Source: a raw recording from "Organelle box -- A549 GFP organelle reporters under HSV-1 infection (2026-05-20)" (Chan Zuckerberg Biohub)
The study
Live A549 human lung adenocarcinoma cells, each well carrying one GFP-tagged organelle marker, are left uninfected or given mCherry-tagged herpes simplex virus 1 (HSV-1) and imaged every 3 h on a spinning-disk confocal.

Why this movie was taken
It is one of 15 fields of infected well B3 (MOI 3) with the LAMP1 marker; uninfected control fields come from well A3. It was not chosen for what it shows and may be uneventful. Four panels show one field: top left, GFP-tagged LAMP1 (lysosome marker), a maximum projection that may not span the cells' whole depth; top right, label-free phase, one plane; bottom left, the virus's mCherry, which fills infected cells, one plane; bottom right, Hoechst (DNA), one plane. There are 8 frames, at 0, 3, 6, 9, 12, 15, 18 and 21 h after virus was added; 0.349 µm per pixel. Contrast is fixed, with gamma 0.7, and the brightest parts can saturate. Bleaching, drift and focus are uncorrected. Cells can move, divide or detach unseen between frames. Fields of one well may overlap and are not independent replicates.

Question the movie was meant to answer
Do the LAMP1 signal, cell shape and cover, viral mCherry and nuclei change over 21 h after virus is added, and if so when and in which cells?

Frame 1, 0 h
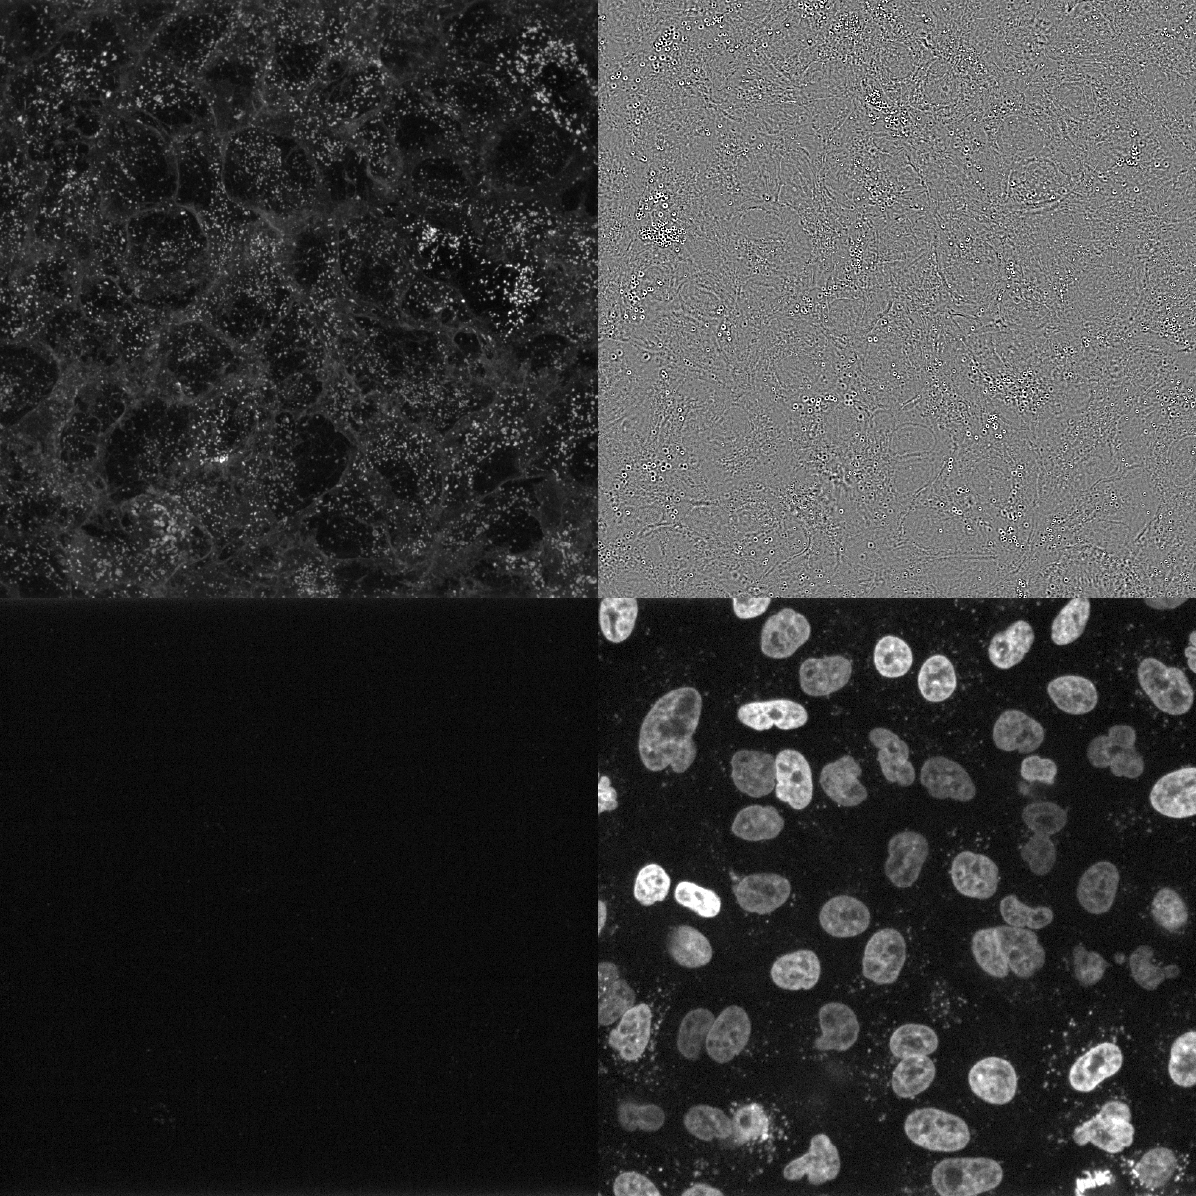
These A549 cells form a nearly confluent epithelial sheet in which LAMP1-GFP marks lysosomes and late endosomes, the acidic compartments that degrade endocytosed and autophagic cargo. LAMP1 is a membrane glycoprotein made in the ER and delivered through the Golgi, partly by way of the plasma membrane. That traffic probably explains the faint signal along cell borders and through the cytoplasm, behind the hundreds of discrete puncta. The puncta surround dark nuclear areas, and some cells hold denser, brighter lysosome clusters than their neighbours.

The experiment asks how HSV-1 remodels this system. From other work, capsids travel along microtubules to nuclear pores, and viral DNA then replicates in nuclear compartments that push host chromatin aside, while virion assembly and egress draw on host membrane traffic.

At 0 h the cells show no viral gene expression, as expected before incoming genomes are transcribed: no cell is filled with mCherry. A few faint specks lie over one lysosome-rich cell that also has Hoechst specks, so they are probably autofluorescent lysosomal contents. Most nuclei have textured chromatin with dark nucleoli. Several are lobed or closely paired, a baseline irregularity that predates any viral effect. One compact, very bright DNA bar at the lower edge is probably a metaphase plate. Other Hoechst specks around nuclei may be dye held in lysosomes, or debris. Clustered refractile granules in phase are probably lipid droplets or vesicles.

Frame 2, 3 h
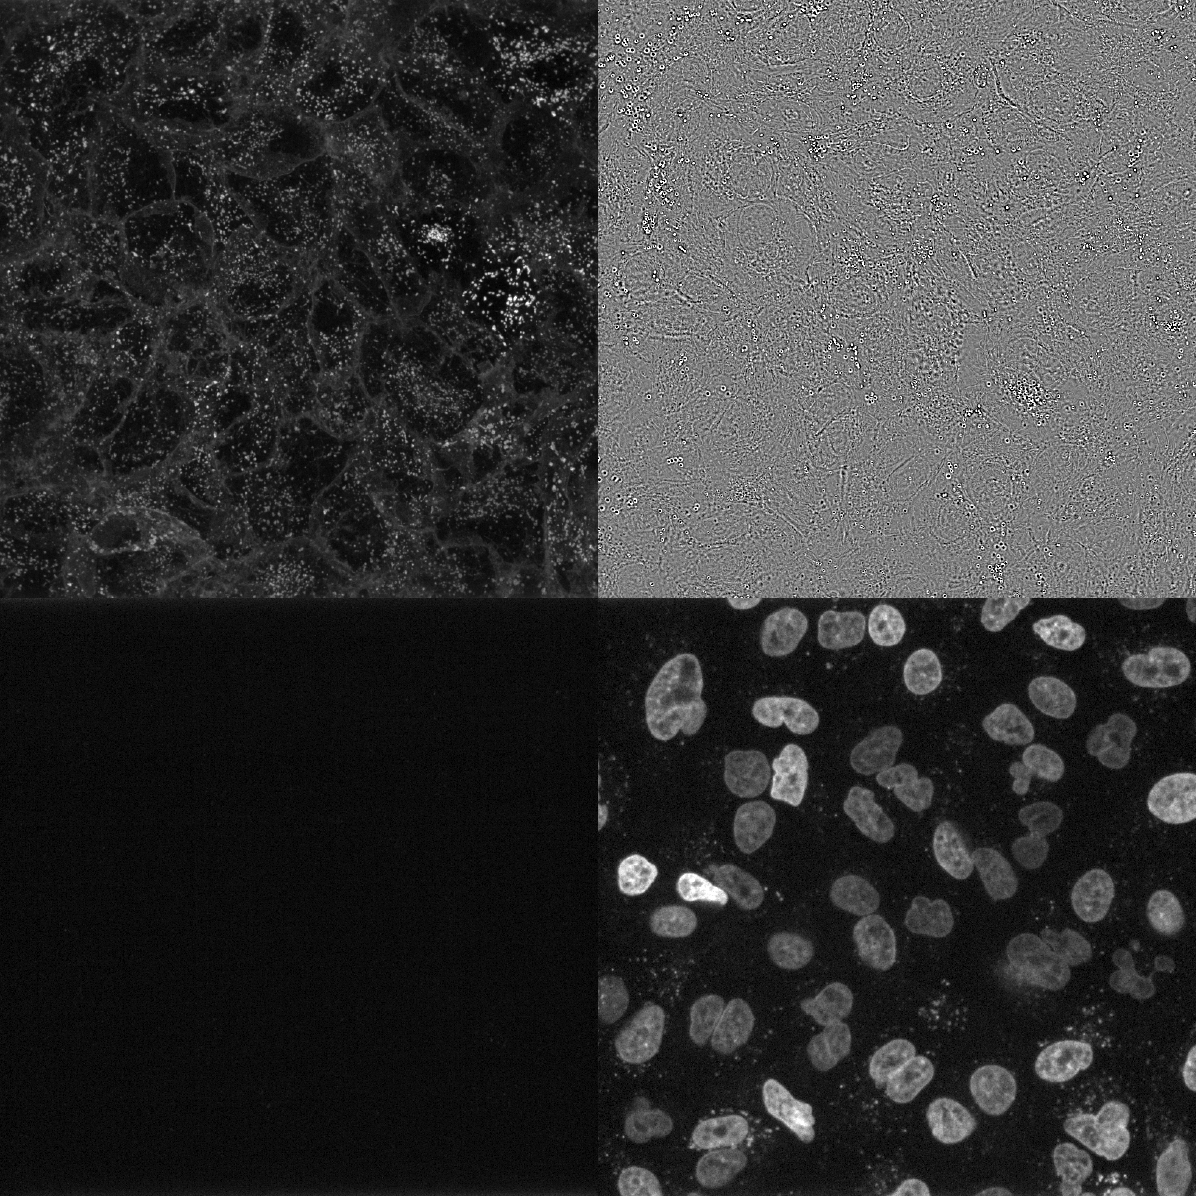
The sheet stays intact and still shows no detectable viral gene expression: mCherry remains at background in every cell. That does not rule out entry, because the reporter must be transcribed, translated and matured before it can be seen.

Lysosomes change most in two neighbouring cells. One gathers its LAMP1 puncta into a compact, probably perinuclear cluster, while the other now holds fewer-looking, larger and brighter puncta against dark cytoplasm. Fusion, or dynein-driven inward transport, could do this, and in infected fibroblasts lysosomes do move toward the nucleus early (PMC7948757). But both cells already had dense lysosomes at 0 h, and uninfected fields also contain a few cells with unusually dense lysosomes, so a viral cause is not shown. Elsewhere puncta remain dispersed.

Nuclei shift and rotate as the cells move within the sheet. Most have dimmer Hoechst, though nucleoli and chromatin texture persist in many. Median nuclear brightness falls by about 20%, against roughly 5–15% in two uninfected fields, so bleaching or dye redistribution probably explains at least part of the loss, and nothing yet indicates viral displacement of chromatin. The suspected metaphase plate is gone and only specks remain nearby; without an identifiable daughter pair, that mitosis remains unconfirmed.

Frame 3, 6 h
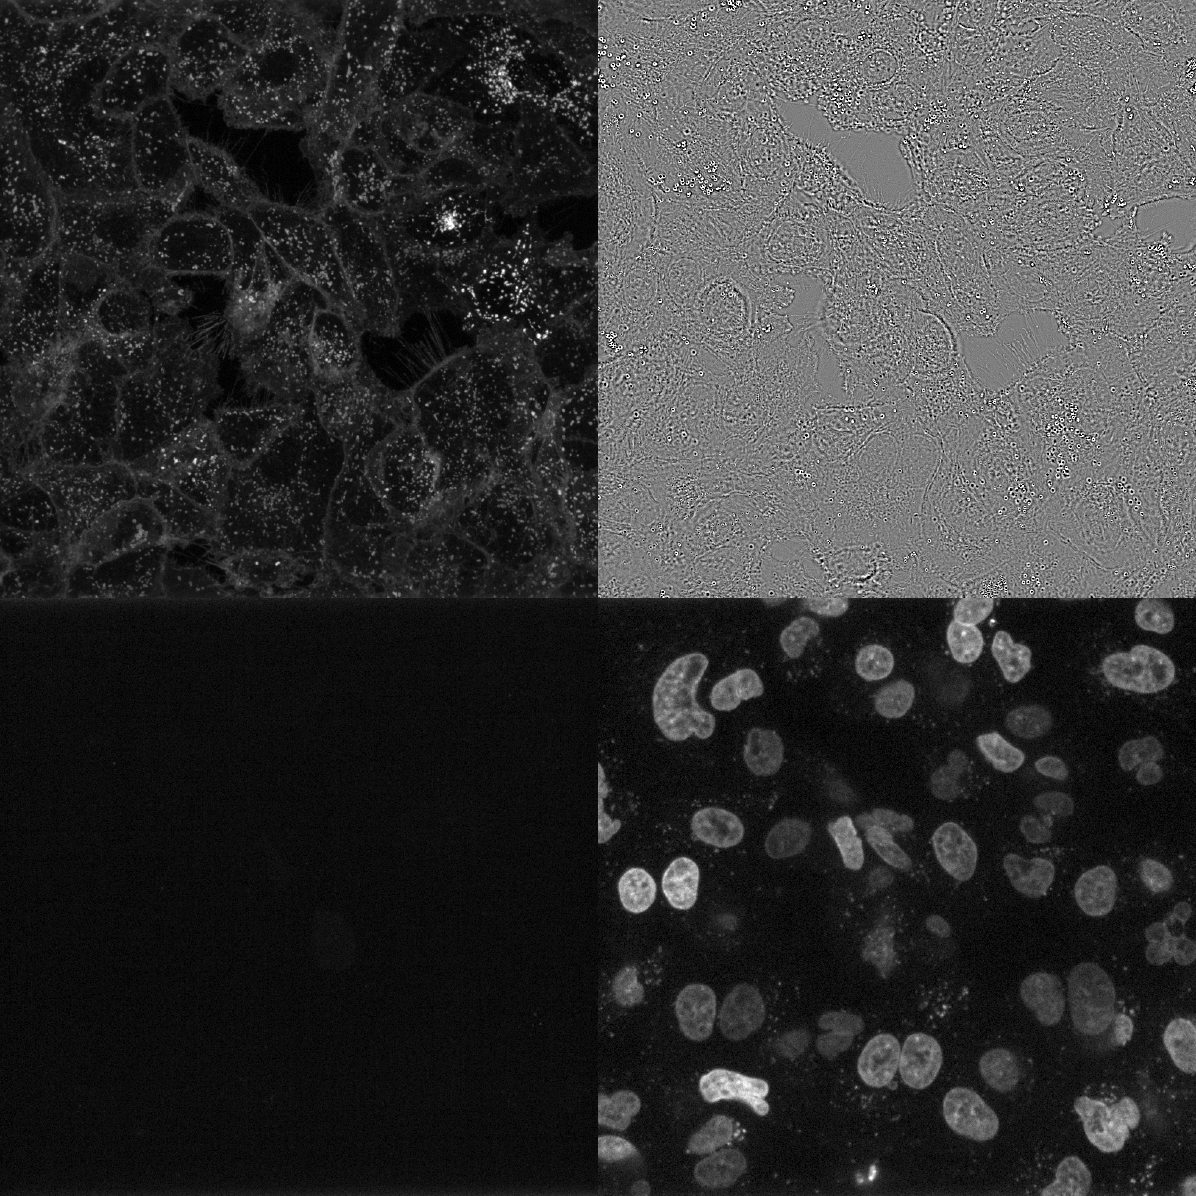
The epithelial sheet loses its continuity as cells pull apart and expose bare substrate in several gaps, about 2–3% of the field. Cells bordering the gaps keep thin LAMP1-GFP-positive threads spanning the bare areas, which are probably retraction fibres: membrane tethers still held by adhesions after the cell edge withdraws. Near the central gaps some cells have rounded or thickened, with strong curved edges in phase, and several nuclei there are dim and blurred, probably because their cells have risen out of the single Hoechst plane.

One rounded cell beside a gap now shows mCherry barely above background, the first hint of viral gene expression. HSV-1 is known to disrupt adhesion and the cytoskeleton, so the retraction may be an early cytopathic effect in cells whose reporter is still undetectable. Two uninfected fields on the same imaging schedule do the opposite, closing gaps they began with, so imaging alone is an unlikely cause; those sheets were sparser at the start, so tension from crowding is not excluded.

The clustered lysosomes in one of the two bright cells persist, now tighter and beside its two close nuclei, while its neighbour keeps large scattered puncta. The clustered cell may carry a trace of mCherry just above the noise; the neighbour shows none.

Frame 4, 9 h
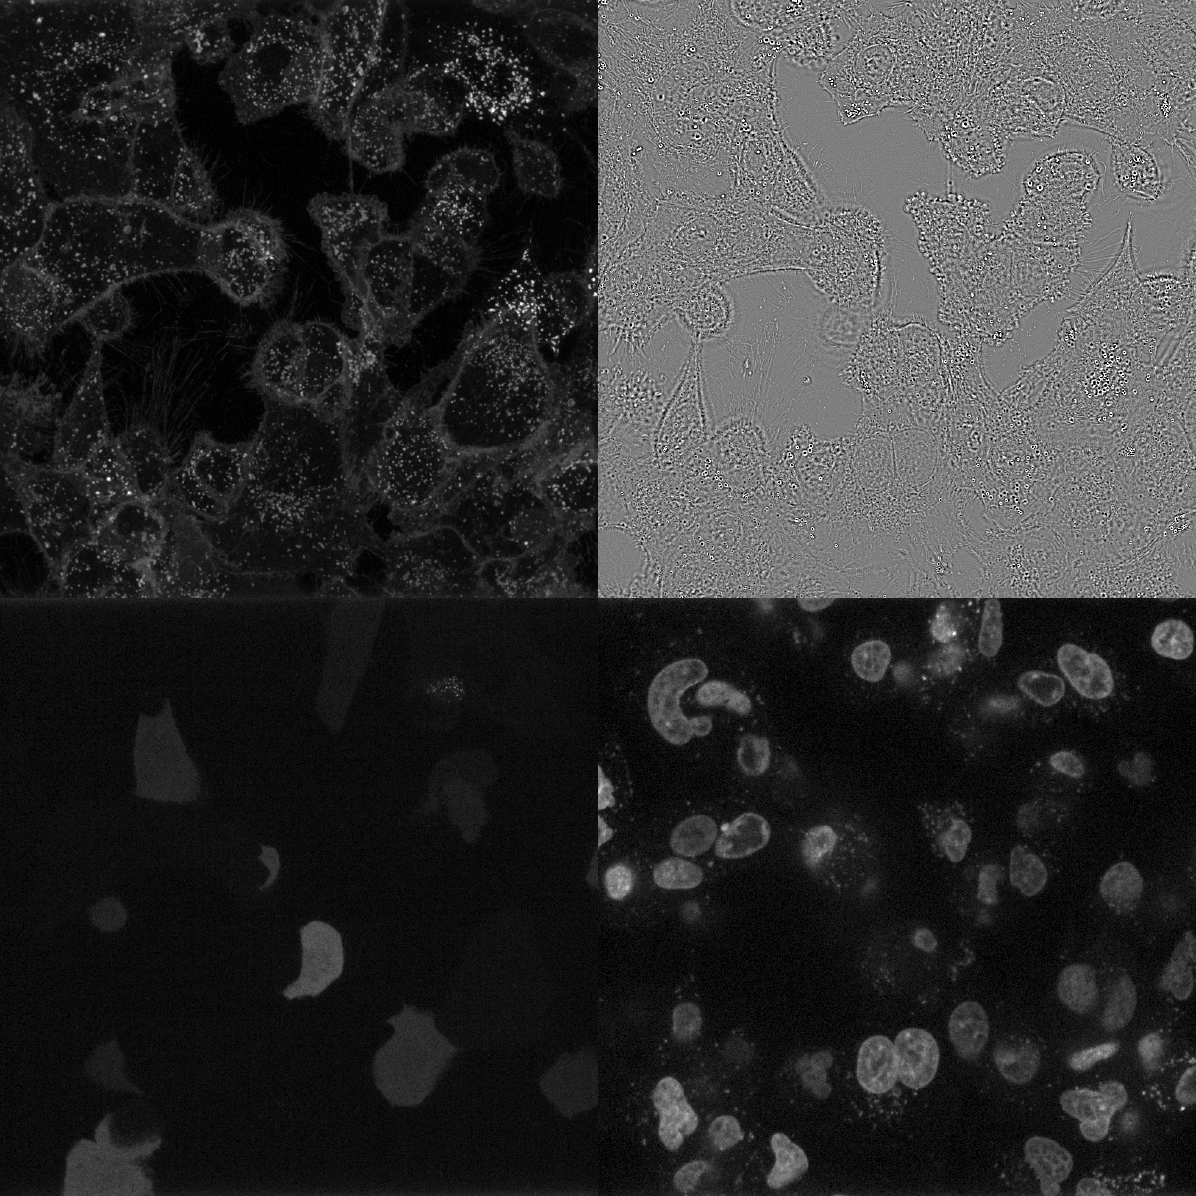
Viral gene expression is now plain and very uneven. About a dozen cells have clear mCherry and several spread cells have a faint trace, which probably reflects differences in genome dose and in when transcription began; even in deliberately synchronised HSV-1 infection, onset varies between cells by more than 3 h (PMC5671993). The brightest is a crescent-shaped cell in the centre, probably the one that was barely positive at 6 h.

Chromatin in three nuclei has withdrawn to a thin Hoechst rim around a dark interior, as expected when HSV-1 replication compartments expand and push host DNA to the edge (PMC6832731). One lies in an mCherry-filled cell and one coincides with mCherry specks, of uncertain origin. The third lies in a spread cell with only a trace of mCherry, so reporter level is a poor guide to how far replication has gone.

The gaps have widened and merged to about 15% of the field, leaving rounded or tapered cells and long LAMP1-positive retraction fibres. Some retracting cells lack visible mCherry while some positive cells remain spread, so expression level alone does not predict retraction.

LAMP1 puncta stay dispersed in most cells, including positive ones. The tight lysosome cluster has probably loosened: in the same place, an mCherry-positive cell now holds a broader dense patch of puncta. Its large-puncta neighbour persists, tapered and without visible mCherry.

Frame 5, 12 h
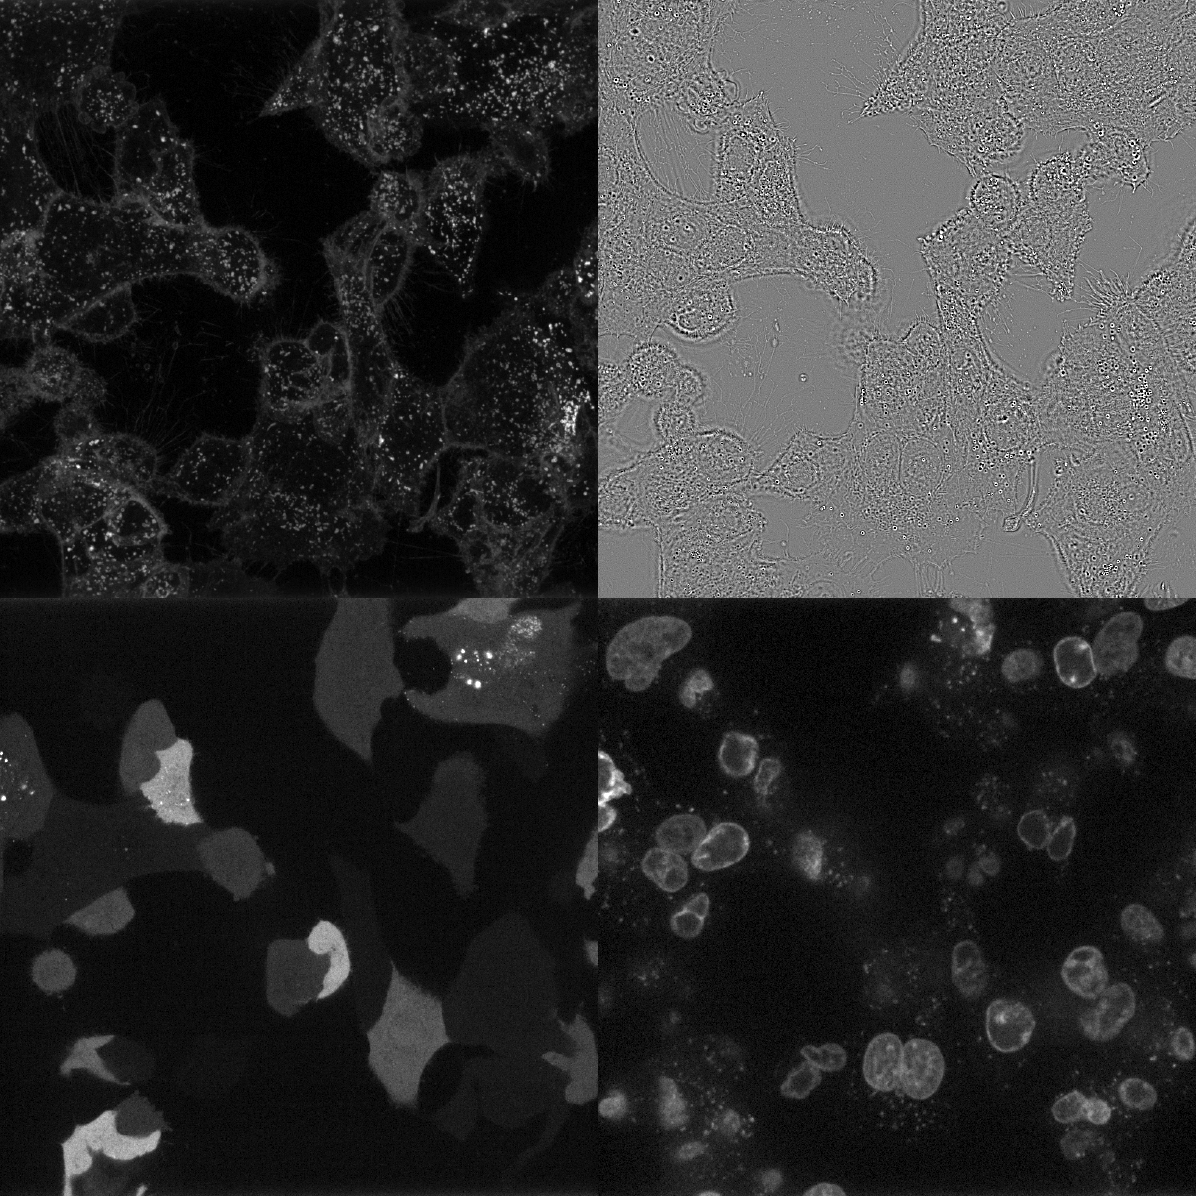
Viral gene expression spreads through much of the remaining sheet: roughly twice as many cells now show mCherry as at 9 h, and the positive central cells have brightened. Intensity remains very uneven, so these cells probably began expression at different times or with different genome doses.

Chromatin has marginated in many more nuclei, leaving Hoechst-bright rims around dim interiors, probably as replication compartments expand. One cell below the centre was already mCherry-positive at 9 h with no chromatin rim, and its nucleus now has a clear one. The cell that probably held the tight lysosome cluster now has rims in both of its nuclei, and its large puncta are spread through the cytoplasm. A nearby binucleate cell below the centre, with almost no mCherry, keeps its chromatin texture.

mCherry foci overlie a rimmed nucleus in the large upper-right cell and a finer cluster overlies its neighbour; a cell at the left edge has similar foci. These could be nuclear viral assemblies or reporter aggregates.

Bare substrate reaches about a quarter of the field as cells retract, rounding or trailing LAMP1-positive fibres. Lysosomes stay mostly scattered, even in positive cells, so LAMP1 shows no uniform response to infection.

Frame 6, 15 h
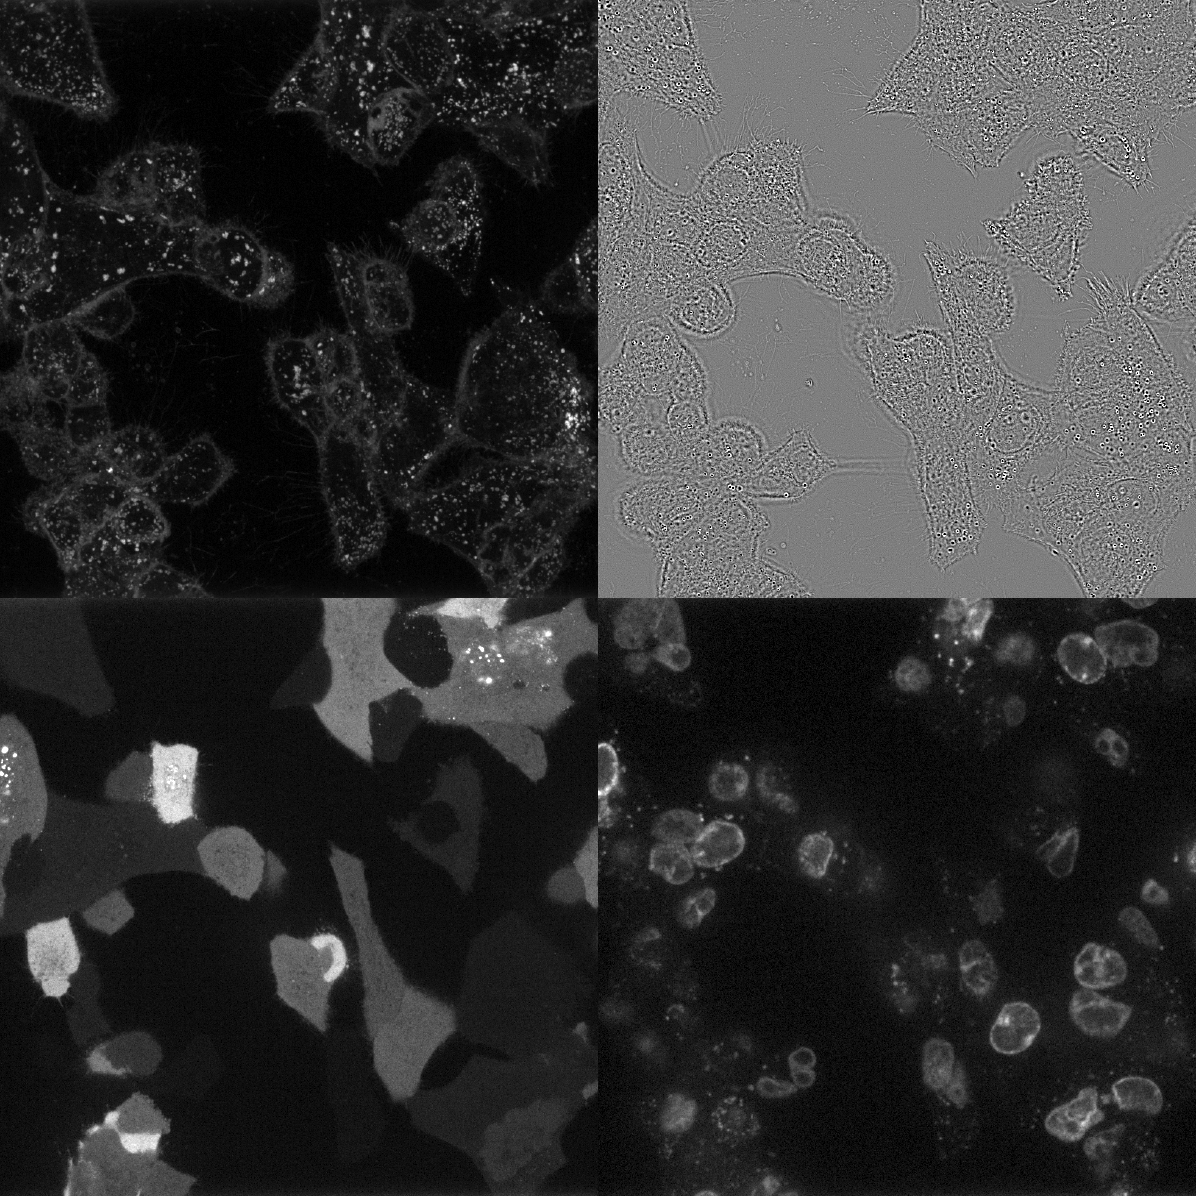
Viral gene expression keeps rising, both in cells already positive and in late starters: the elongated central cell goes from barely detectable mCherry to clearly positive, and the top-left cell is now faintly positive. Near the left edge, a cell that was a small sphere at 12 h has probably become the wider, angular cell now among the brightest.

Lysosomes now change in some infected cells. In the mCherry-positive cell at the tip of the left cell group, small scattered puncta give way to fewer, larger LAMP1 bodies around a nucleus that now shows a marginated chromatin rim. The large, dimly positive cell beside it and the bright upper cell also hold coarser bodies, and a positive central cell shows clumps. Fusion, swelling or inward transport could explain this. Lysosomes in two uninfected fields remain fine at this time, which makes an infection effect more likely, yet some neighbours here keep fine puncta, so the response is not uniform.

Retraction continues, leaving about a third of the field bare, and still does not track mCherry level. The spread, paired-nucleus cell below the centre has probably contracted into a narrow column, although its mCherry remains very faint. Thin strands still span some gaps. mCherry foci overlie a dim nucleus in the bright rectangular cell, resembling those in the upper-right cell.

